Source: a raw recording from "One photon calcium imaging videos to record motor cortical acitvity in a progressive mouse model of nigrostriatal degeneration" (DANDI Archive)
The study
The authors image primary motor cortex (M1) repeatedly in freely moving MitoPark mice, which gradually lose nigrostriatal dopamine neurons, and in control mice, during a reach-to-grasp task. They ask how cortical activity and skilled movement relate to declining striatal dopamine.

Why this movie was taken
It is one of many sessions in the collection, not chosen for its content. It shows control mouse ncb1790 (non-parkinsonian) at the 16-week age point. Viral GCaMP6f (CaMKII promoter; brighter when calcium rises as a neuron fires) is in M1 excitatory neurons, listed as layer 5 intratelencephalic cells, seen from the side through a prism lens with a head-mounted microscope. Left: fluorescence with out-of-focus glow; any blood vessels look dark. Right: the same field as local change from baseline (dF/F minus its 25 px blur, scaled -0.2% to +3.0%); active neurons appear as bright spots, but vessel edges can show with motion or width changes. Field-wide changes are removed on the right. Recorded at 20 Hz, 7 raw frames averaged per movie frame (0.35 s), 0 to 59.45 s of a longer session. No motion correction was applied here; reach times and spatial scale are not given, and the view may be rotated or mirrored.

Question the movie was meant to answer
Which places in the field show calcium changes during a control session, when, and how do they vary over the minute?

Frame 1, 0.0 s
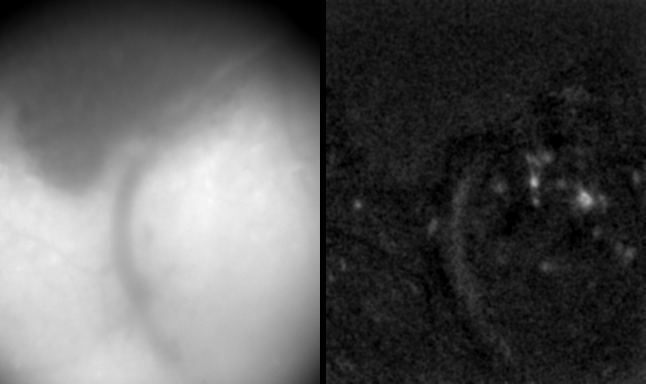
The system is a patch of primary motor cortex in a freely moving control mouse, where layer 5 intratelencephalic neurons normally send motor-related signals to other cortical areas and the striatum. When such a neuron fires, calcium enters through voltage-gated channels and GCaMP6f brightens, then fades over some hundreds of milliseconds as calcium is cleared, so each spot reports recent spiking rather than single spikes. With nigrostriatal dopamine presumably intact, this recording offers a reference for MitoPark mice: which cells are active, how often, and whether together.

At this moment activity is sparse and uneven. Most active sites lie in the bright tissue on the concave side of a large curved vessel, including one strong compact source, probably a soma or tight cell group, and a nearby column of spots that forks at one end. That column could be a neuron with its dendrite, or several stacked cells; its time course may tell. Only a few weak sites appear across the vessel, and the dim region beyond the labelled tissue is silent, probably because it holds little indicator or is obscured. The vessel itself shows as a faint bright band with a darker flank, which fits slight tissue movement or a change in vessel width better than neuronal firing.

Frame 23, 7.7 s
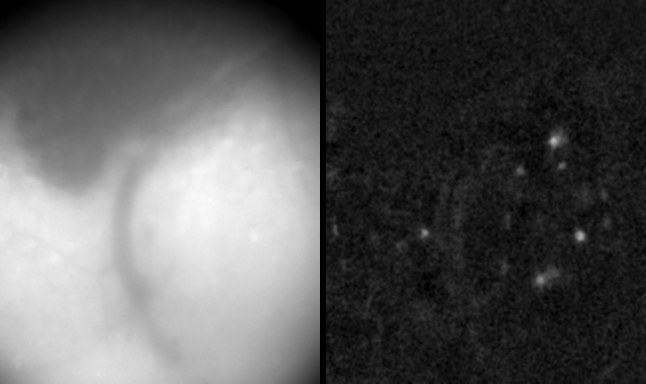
Activity passes from one set of neurons to another over these eight seconds. The unprocessed fluorescence also swings by about 1.5% over the whole view, and that shared part is removed from the local signal, so common drive cannot be judged from the spots alone. The strong source beside the column falls to about a quarter by 5 s and lingers faintly to about 7 s. Virally expressed GCaMP6f in other cortex halves in about 0.35 s after a response (PMC4177405), so the cell or group probably kept spiking at a falling rate. As it fades, a compact neuron-sized site below it lights up from 4.6 s, peaks at 5.6 s, sinks to about a third by 7.3 s and is rising again at 7.7 s, which suggests successive bursts.

Other cells repeat more briefly. A neuron near the tissue's upper edge flares at 2.8 s and again at 7.3 s, when it becomes the brightest source, and a lower cell is active around the same two times. One near the former column peaks at 6.6 s, and a cell across the vessel is active at 7.7 s.

The column's upper spot brightened to 0.7 s while the lower ones faded, favouring several cells over one neuron and its dendrite. The vessel band surged at 2.4 s with a dark flank, then subsided, probably reflecting brief tissue movement. Without reach times, this sequence cannot be tied to behaviour.

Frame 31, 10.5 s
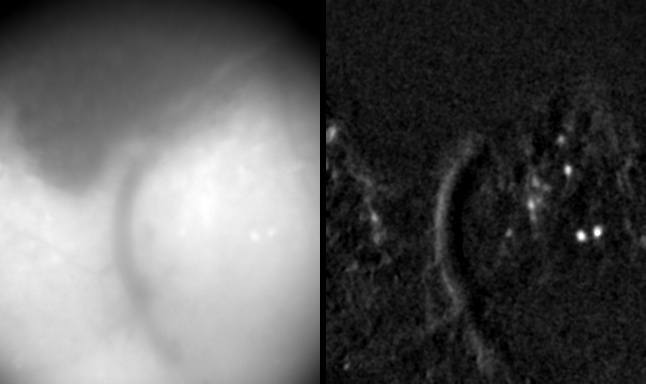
The neuron that switched on by about 5 s now fires its strongest bout, and a close neighbour joins as that bout wanes. The first had sunk to about a third of its earlier peak by 7.3 s, then climbs from 7.7 s to a peak near 8.8 s, stays near it to 9.5 s and has lost over a third by 10.5 s, so this is a second burst of spiking rather than one level plateau. The second rises from 9.8 s and by 10.5 s is at least as strong as the first. Both stand out in the unprocessed fluorescence, so these are two real sources, but the second's late start and the opposite trends argue against a simple shared trigger.

Elsewhere the turnover continues: the lower pair fades by about 9 s, a cell close to the upper-edge neuron is active from 8.4 s and peaks near 9.4 s, and a small cluster nearer the vessel hands activity from one site to another between 8.7 and 10.5 s.

The vessel's bright outer edge and dark inner flank strengthen steadily from 8.0 s. One-sided contrast, with similar relief across the tissue, fits a drift toward the concave side better than dilation, which would darken both edges. Faint streaks across the vessel may therefore be motion, not firing.

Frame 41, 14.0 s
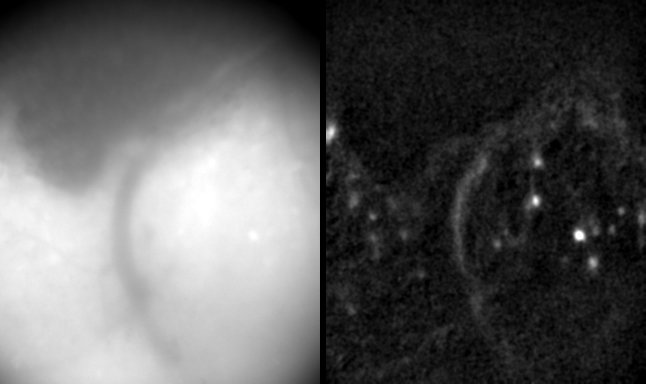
Active neurons regroup over this interval, and the close pair separates. Both cells dim by 11.5 s, but only the first brightens again by 12.2 s and stays strong to 14.0 s, while its neighbour sinks to a faint signal. The first probably resumed spiking while the second largely stopped, supporting separate drive.

Across the vessel, one neuron flares at 11.2 to 11.5 s, visible in the unprocessed fluorescence, then fades. It lies on a streak I had suspected was motion, so part of that signal was real firing.

Between 12.2 and 12.9 s several cells switch on together: two in the former column area, one below the pair and a few farther from the vessel. Shared input could recruit such a group, but one occurrence cannot separate that from chance overlap.

By 14.0 s the vessel's inner edge, previously dark, is bright, so the tissue has probably shifted back. The compact sources persist through this, which argues against motion as their cause.

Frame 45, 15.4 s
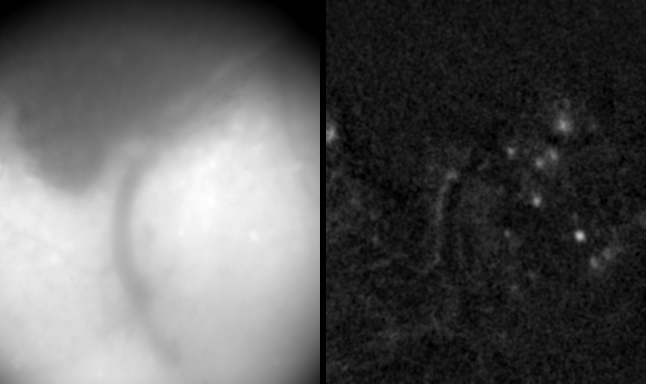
Activity is now shifting toward the tissue's far edge while the established neurons wind down. The long-active cell and the two column sites dim gradually to 15.4 s without going dark, which fits slowing spiking better than an abrupt stop. Near the column's upper end, three sites emerge together by 15.0 s: one beside the upper column cell, one closer to the vessel, and one nearer the tissue edge that becomes the brightest by 15.4 s. Their near-joint onset could reflect shared input, and it is the second such regrouping in about three seconds, but coincidence remains possible. Another faint site joins the cell below the former pair at 15.4 s.

The unprocessed fluorescence of the whole view, including the dim region, peaks near 14.3 s at about 2% above its usual level and is back by 15.4 s. It coincides with the greatest tissue displacement. In other one-photon recordings such shared background can come from out-of-focus cells and neuropil, blood flow or focus (PMC5871355), and this movie cannot separate them.

The displacement then relaxes, leaving a thin bright outer edge. The new sites sharpen as this relief fades, favouring firing over motion, although displacement may have masked their true onset. The faint thread between the column cells also fades with it, so it is weak evidence for a shared dendrite.

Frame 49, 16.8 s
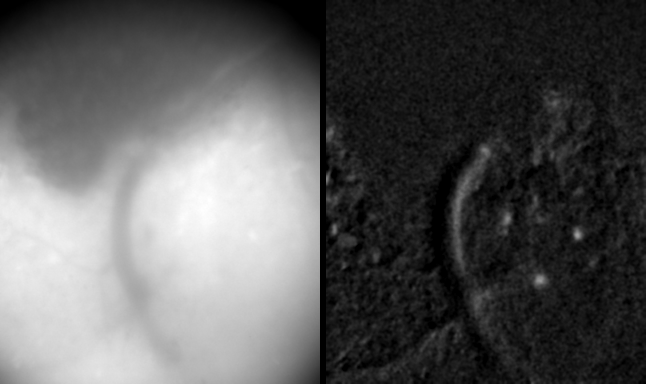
Active firing now moves from the tissue's far edge toward a neuron lower in the patch, at the same place as the lower cell that fired briefly near 2.4 and 7.3 s. It stands out again by 16.1 s and brightens through 16.8 s. A ramp over about 0.7 s suggests continuing spikes adding calcium faster than it is cleared. It starts before the strongest tissue displacement and holds its round shape and place, favouring real firing. Meanwhile the far-edge site falls to about half by 16.1 s and the cells below the former pair fade by 16.4 s, so the regrouping at 15.0 s was brief. The long-active neuron largely holds until 16.4 s and is only somewhat weaker at 16.8 s, so its firing declines more slowly than its neighbours'.

The vessel's inner edge brightens and its outer edge darkens sharply at 16.8 s, which fits another tissue shift toward the convex side. The upper column sites had already weakened, but this shift may hide what remains. It also makes the elongated site nearer the vessel uncertain. A spot at the vessel's upper end appears before the surge, so it could be a neuron or early movement.

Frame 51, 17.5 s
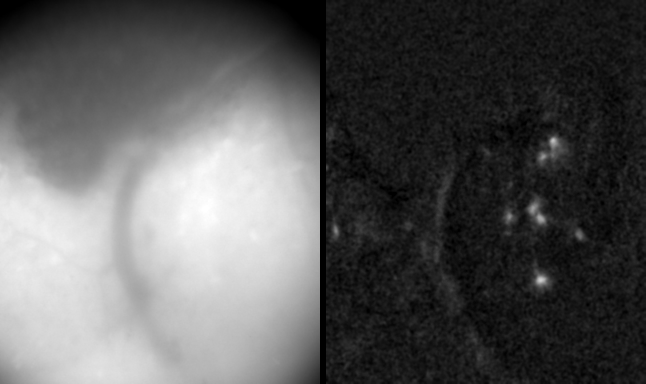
Several neurons are now recruited almost together, in the broadest regrouping since the one near 15.0 s. A tight group toward the upper tissue and a close pair near the former column both emerge by 17.1 s and sharpen into compact sites by 17.5 s. The brightest of the upper group is the upper-edge neuron that flared at 2.8 and 7.3 s, so recruitment here draws on a cell already used twice. The lower neuron also brightens further, so calcium is still entering faster than it is cleared. A thin process seems to rise from it, possibly a proximal dendrite. Meanwhile the long-active neuron keeps weakening, so any shared drive does not reach every cell. Across the vessel, one site at the field's edge also brightens.

The vessel's strong relief collapses by 17.1 s as the tissue shifts back, while these sources grow, which favours firing. The elongated site nearer the vessel survives the shift, so it is probably a real source. The spot at the vessel's upper end fades along with the band, but it had appeared at 16.1 s before the tissue moved, so a brief firing event there remains possible. The recruitment follows the displacement closely and might accompany a body movement, but the shift could have masked earlier onsets.

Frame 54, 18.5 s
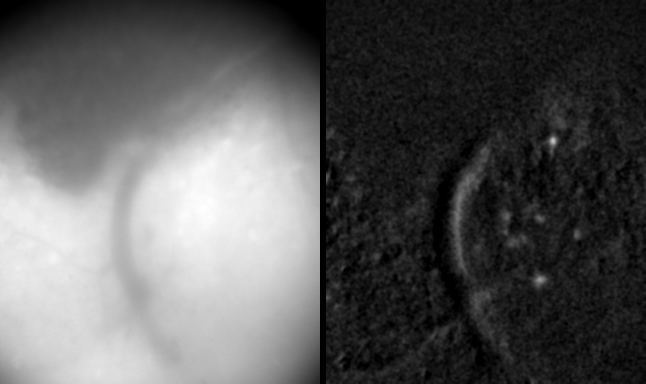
The recruited ensemble is breaking up, with each neuron leaving at its own pace, so the near-joint onset did not lead to sustained common firing. In the upper group, one cell brightens sharply by 17.8 s as its close neighbour fades, then weakens by 18.5 s. A thin tail runs down from it at 17.8 s and shortens to a stub, probably calcium in a proximal dendrite, although a second source just beneath is possible.

The close pair and the former-column cell hold to 17.8 s, then dim clearly by 18.2 s, a fall over about 0.7 s that fits calcium clearance after spiking slows or stops. The lower neuron declines more gently, suggesting some continued firing, and its own faint process is lost.

The tissue shifts toward the convex side again, strongly by 18.5 s, brightening the vessel's inner edge. Dimming began before that peak, so motion is not its only cause, but the diffuse patch new at 18.5 s below the former-column cell may be displacement.

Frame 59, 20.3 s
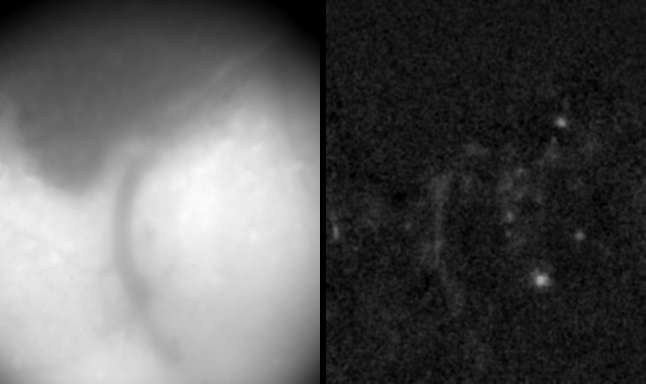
Firing is handed between neighbours again, and the lower neuron re-engages instead of leaving with the ensemble. In the upper group, a cell just above the bright one emerges at 18.9 s, peaks near 19.6 s and is fading by 20.3 s, while the first cell shrinks to a trace. This upper cell lies at about the place of the far-edge site that led at 15.4 s, so it is probably the same neuron firing again. The overlapping but opposite courses of the two neighbours indicate separate spiking. The neuron that stayed active from about 5 to 17 s also returns, flaring by 19.2 s, holding to 19.6 s and then dimming, and a faint site across the vessel follows a similar course, gone by 19.9 s.

The lower neuron falls to about half its 17.5 s level by 19.6 s, then recovers to become the brightest source by 20.3 s. The dip remains once the tissue shift is allowed for, so it probably reflects slowed and then resumed spiking. The recovery coincides with the vessel's relief collapsing by 19.9 s as the tissue shifts back, but other cells fade over the same frames. The diffuse patch below the former-column cell is lost as the relief subsides, supporting displacement as its cause.

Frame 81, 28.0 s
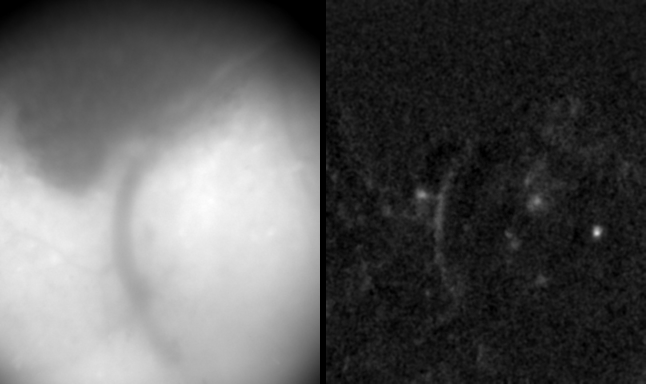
The patch goes through another broad regrouping, then returns to sparse firing led by different neurons. By 21.7 s several cells are active together, led by a bright source in the former column and the upper-edge neuron that also flared at 17.8 s. The column source weakens by 22.7 s while two cells above it come on. One of these, the cell that fired at 6.6 s, strengthens by 24.1 s as its partner weakens, so the group breaks up cell by cell again. Across the vessel, one neuron bursts from 23.1 s and rivals the lower neuron at 23.4 s before fading by 25 s.

The lower neuron peaks near 21 s, falls by half by 22.7 s, reaches its highest level at 23.8 s, then declines to a trace by 28.0 s. The dip remains once displacement is allowed for, so these are two firing bouts, and the decline over nearly four seconds suggests tapering spiking.

Field-wide fluorescence falls by about 2% between 25.2 and 26.2 s and recovers only partly by 28.0 s. Its cause is not visible, but single cells do not share this course.

By 28.0 s a far-side cell leads, also visible in the unprocessed fluorescence. It is the close neighbour that fired at 10 to 12 s, now active without its former partner. A softer source near the column and a compact site just across the vessel are probably two more neurons, although the bright outer vessel edge beside the second leaves motion possible.

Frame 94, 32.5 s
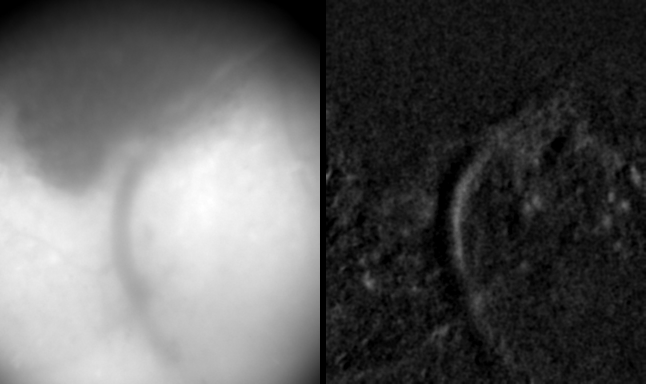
The patch hands activity from the far-side cell to a short-lived group, while one column-area neuron stays engaged. The far-side cell falls to about half by 28.7 s and the site across the vessel fades with it, consistent with calcium clearance after firing slows. The softer column source becomes compact by 29.4 s without changing place, dims at 30.1 s but remains detectable to 32.5 s, probably through repeated spiking. A second, weaker source beside it comes and goes at 30.4 s and again from 32.2 s.

A cell nearer the vessel leads at 29.4 s, then two toward the far side join by 30.1 s, one of them at the place of the neuron active from about 5 to 17 s. All three are weak or lost by 31.1 s, when an upper-column cell and a farther far-side cell take over, only to dim by 31.8 s.

Both vessel edges are faintly bright at 30.1 s, which could mean slight narrowing or back-and-forth movement. At 32.5 s the strong one-sided relief fits a shift toward the convex side, leaving many new far-side spots uncertain. The lower site across the vessel appeared by 31.8 s, before this surge, favouring a neuron.

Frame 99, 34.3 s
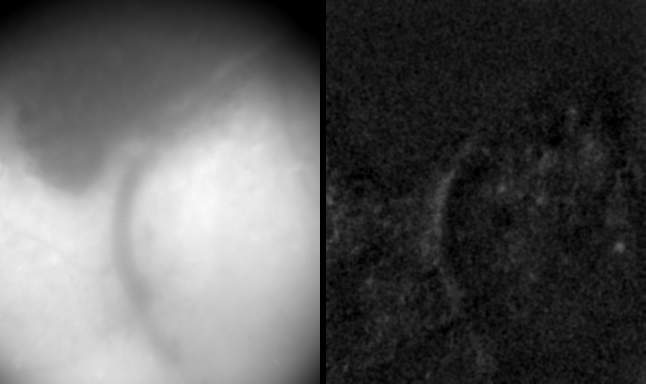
The patch passes through another brief, staggered round of firing, then quiets, leaving one far-side neuron as the main active cell. The lower site across the vessel brightens at 32.9 s and dims by 33.2 s as a neighbour nearer the vessel peaks; both are nearly lost by 33.6 s. Their offset timing, seen while the vessel relief is weak, supports two neurons spiking separately. An upper-column cell is active at 32.9 to 33.2 s and gone by 33.9 s. The far-side neuron is the one that fired near 31 s. It fires again from 32.9 s, peaks at 33.2 s and falls to well under half by 34.3 s, consistent with a second short burst followed by calcium clearance. The column-area neuron active to 32.5 s is now at most a trace.

The vessel relief collapses at 32.9 s, returns at 33.6 s and reverses by 33.9 s. Such rapid alternation fits tissue rocking, perhaps from body movement, better than vessel dilation. Many far-side spots weaken with the first collapse, so displacement probably contributed to them. The far-side neuron stays compact throughout, which favours firing.

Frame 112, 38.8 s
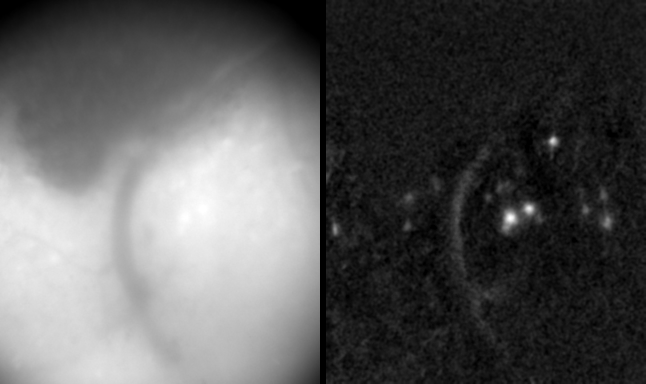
The patch fires in two rounds about three seconds apart, and several of the same neurons take part in both, the clearest sign so far of repeated co-recruitment. By 35.0 s, three upper-column sites and some far-side cells are active. By 35.7 s the upper-column sites weaken, while a central pair, a neuron near the tissue's upper edge and two sites across the vessel stand out. Most fade by 37.4 s, leaving one weak far-side cell.

The pair returns by 38.1 s, followed at 38.8 s by the upper-edge neuron and stronger far-side signals, while the upper-column sites remain faint. This partial repeat favours shared input, though two rounds cannot exclude coincidence. The pair's balance also reverses: the member nearer the vessel, weaker at first, is brightest at 38.8 s and clear in the unprocessed fluorescence, so each cell's spiking is still set separately.

The vessel's inner edge is bright at both 36.4 and 38.8 s, yet the pair is weak at the first and strong at the second, arguing against displacement as its cause.

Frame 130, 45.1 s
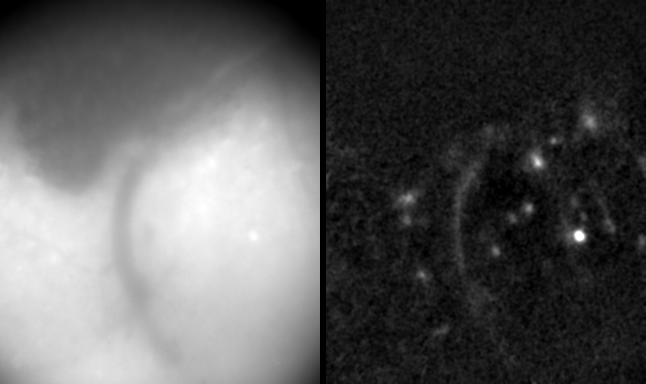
The second round grows into one of the busiest bouts so far before a far-side neuron takes over. The upper-edge neuron is strong by 39.9 s and holds through 43.0 s, so repeated spiking probably kept its calcium high. It then dims by 44.1 s and is a trace at 45.1 s. The central pair stays active alongside it, but the lead passes back to the member farther from the vessel by 40.9 s, again showing separate spiking.

Between 40.6 and 42 s several more cells join almost together: one between the central pair and the upper edge, one beside the pair, and across the vessel a compact neuron with a softer one nearer the vessel, so seven to ten sources are active at once. They persist when the tissue shifts back at 41.6 s, which favours firing. Most of the newcomers fade by about 43 s, while the softer one persists.

An outer far-side cell, seen earlier at 35 to 38 s, peaks at 39.9 s with a thin process running toward the tissue's upper edge. The process rises and fades with the cell while displacement swings, so it is probably calcium in a dendrite, which the side view could expose.

A diffuse patch at 43.0 s gives way by 44.1 s to a neuron bright enough to show in the unprocessed fluorescence, and it still leads at 45.1 s. It lies where the neuron of about 5 to 17 s did, so it is probably the same cell, and a similar thread stands beside it. An upper-group site also sharpens, so the active set has largely changed.

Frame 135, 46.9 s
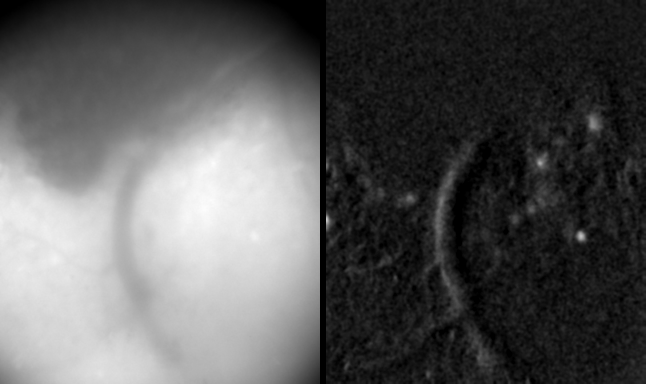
The patch is winding down, with most active cells fading together at different rates and few new ones replacing them. The far-side leader falls to about half over 1.8 s but stays compact, which fits tapering spiking better than an abrupt stop. The upper-group cell and central pair also weaken gradually, while the small site nearer the vessel and the lower cell across it are nearly lost by 45.8 s. The upper-edge neuron that held to 43 s goes on fading. A separate site farther along the upper edge dims to 46.2 s, then partly recovers at 46.9 s; the recovery remains once the tissue shift is allowed for, so renewed firing is probable.

Across the vessel, a site at the field's margin appears by 46.5 s, before the strongest displacement, so it may be a neuron moving into firing or into view. A diffuse glow above the central pair also begins by then, possibly out-of-focus activity.

At 46.9 s the vessel's bright outer and dark inner edges fit a shift toward the concave side, which also outlines a small side branch. The thread beside the leader is gone by 45.5 s, sooner than the cell body. The tissue was about as still at 44.1 s, when it was visible, so displacement alone does not explain it; a thin process may simply drop below detection first as calcium clears.

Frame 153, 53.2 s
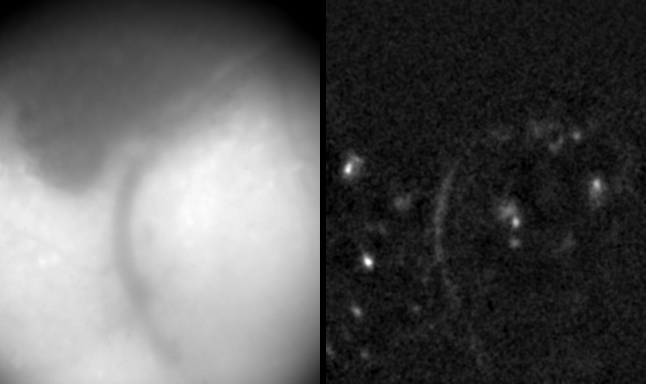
Firing shifts strongly across the vessel, where one neuron joins two on the concave side in a sustained bout. The earlier leader fades by 49.0 s after a brief staggered round in the central and upper-edge cells. A central cell starts at about 47.9 s, a far-side cell at 48.6 s and a compact cell across the vessel at 49.0 s, so the bout assembles over about a second. All three are near their brightest at 51.1 to 51.5 s and stand out strongly from their surroundings, then decline together, each losing about half within roughly two seconds. Such matched courses fit shared drive better than the handovers seen earlier, although their onsets were staggered.

Recruitment continues across the vessel: a diffuse signal near the tissue border sharpens into a strong source by 53.2 s, and a lower cell appears by 51.5 s. A faint group also emerges at the opposite upper edge.

The tissue jumps toward the concave side at 48.3 s, the largest displacement seen so far, holds to about 50.4 s and relaxes by 53 s, perhaps a change in posture. The central cell began just before the jump and the other two after it, so the bout may accompany a movement. The main sources outlast the relief's collapse, favouring firing, but the central cell's thin tail does not and is doubtful as a dendrite.

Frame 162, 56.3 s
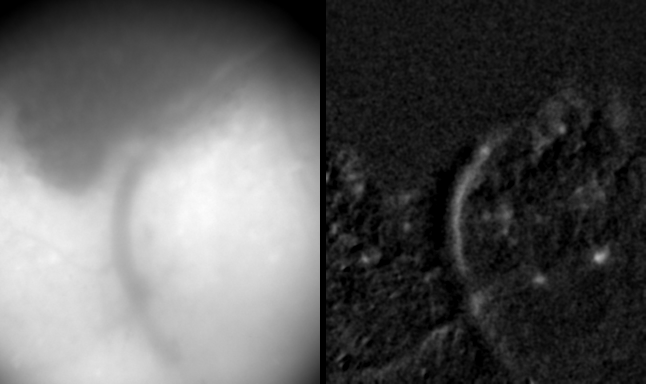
The patch dismantles the ensemble across the vessel and hands firing back to the concave side in short, staggered steps. The strong cell near the tissue border weakens from 53.9 s and is nearly lost by 55.3 s, as is the lower cell. The third active cell across the vessel declines more slowly to a trace, so spiking ends separately in each. A new cell closer to the vessel flares at 54.2 to 54.6 s and fades by 55.3 s, probably a short burst. In the central cluster, the lowest cell brightens as the one above it dims. An upper-edge neuron then leads at 55.3 s, before two lower cells emerge by 56.0 s, the far-side one strongest at 56.3 s. The other is at the place of the lower neuron that dominated from 16 to 26 s.

The vessel relief reverses twice, fitting tissue rocking, and the strong shift at 56.3 s makes the mottling across the vessel unreliable. A spot at the vessel's upper end brightens from 55.6 s but not during the comparable 54.2 s shift, favouring a neuron, and the same place was active at 16.1 to 17.1 s.

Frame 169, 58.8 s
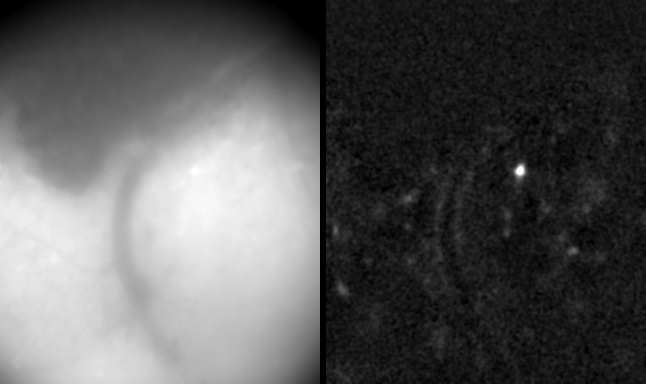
The patch hands firing from the two lower cells to a single neuron between the central cluster and the tissue's upper edge, which becomes one of the strongest sources of the minute. It is the cell that fired near 6.6 s and again at 22 to 25 s. It appears at 57.0 s, climbs through 57.4 s and is brightest at 58.4 to 58.8 s, clear in the unprocessed fluorescence. A rise lasting over a second suggests repeated spikes adding calcium faster than it is cleared. It brightens while the vessel relief falls, returns and falls again, so displacement is not its cause.

The far-side lower cell dims from 56.7 s, and both lower cells are nearly lost by 58.4 s. Across the vessel, a compact cell peaks near 57.4 s and fades by 58.4 s, probably a short burst like those at the same place near 21.7, 35.5 and 40.6 s. A different lower cell emerges at 58.8 s, but one frame cannot show whether it will last.

The upper-edge spots strengthen with the relief at 56.7 and 58.1 s, so displacement contributes to them. One sits where the upper-edge neuron fired earlier and is already rising at 57.7 s, so a weak event there is possible. The spot at the vessel's upper end fades slowly from 56.3 s through changing relief, which fits calcium clearance better than movement.

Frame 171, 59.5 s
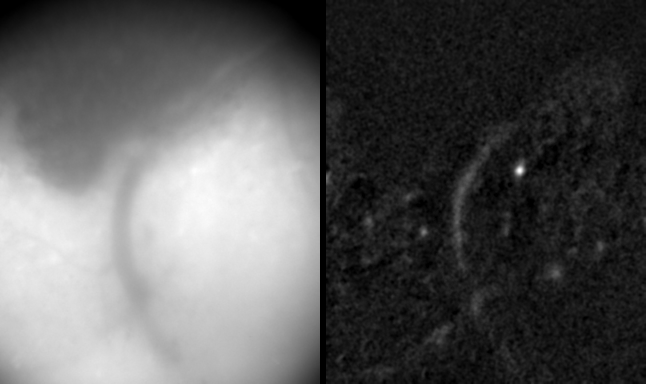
The patch ends the minute with its leading neuron starting to wind down while weaker cells change over around it. That neuron stays compact and in place but dims over the last 0.7 s, consistent with slowing spiking and calcium clearance. The lower cell across the vessel fades from 58.8 s and is lost by 59.5 s, so its signal was brief. The far-side cell is still visible at 59.1 s but nearly gone by 59.5 s, when a softer site below it and a compact site across the vessel appear. The compact one lies exactly where brief signals came at 7.7, 36.4 and 42.7 s, so it is probably a returning neuron. The softer one could be displacement, because the vessel's brightening inner edge fits another shift toward the convex side.

Across the minute, activity in this control patch was sparse and kept changing, mostly on the concave side, with partial regroupings, bouts lasting seconds and several neurons returning more than once. Grouped onsets were at most slightly more common than independent timing would give, so shared input is possible but not established, and the relation to reaching remains unknown.

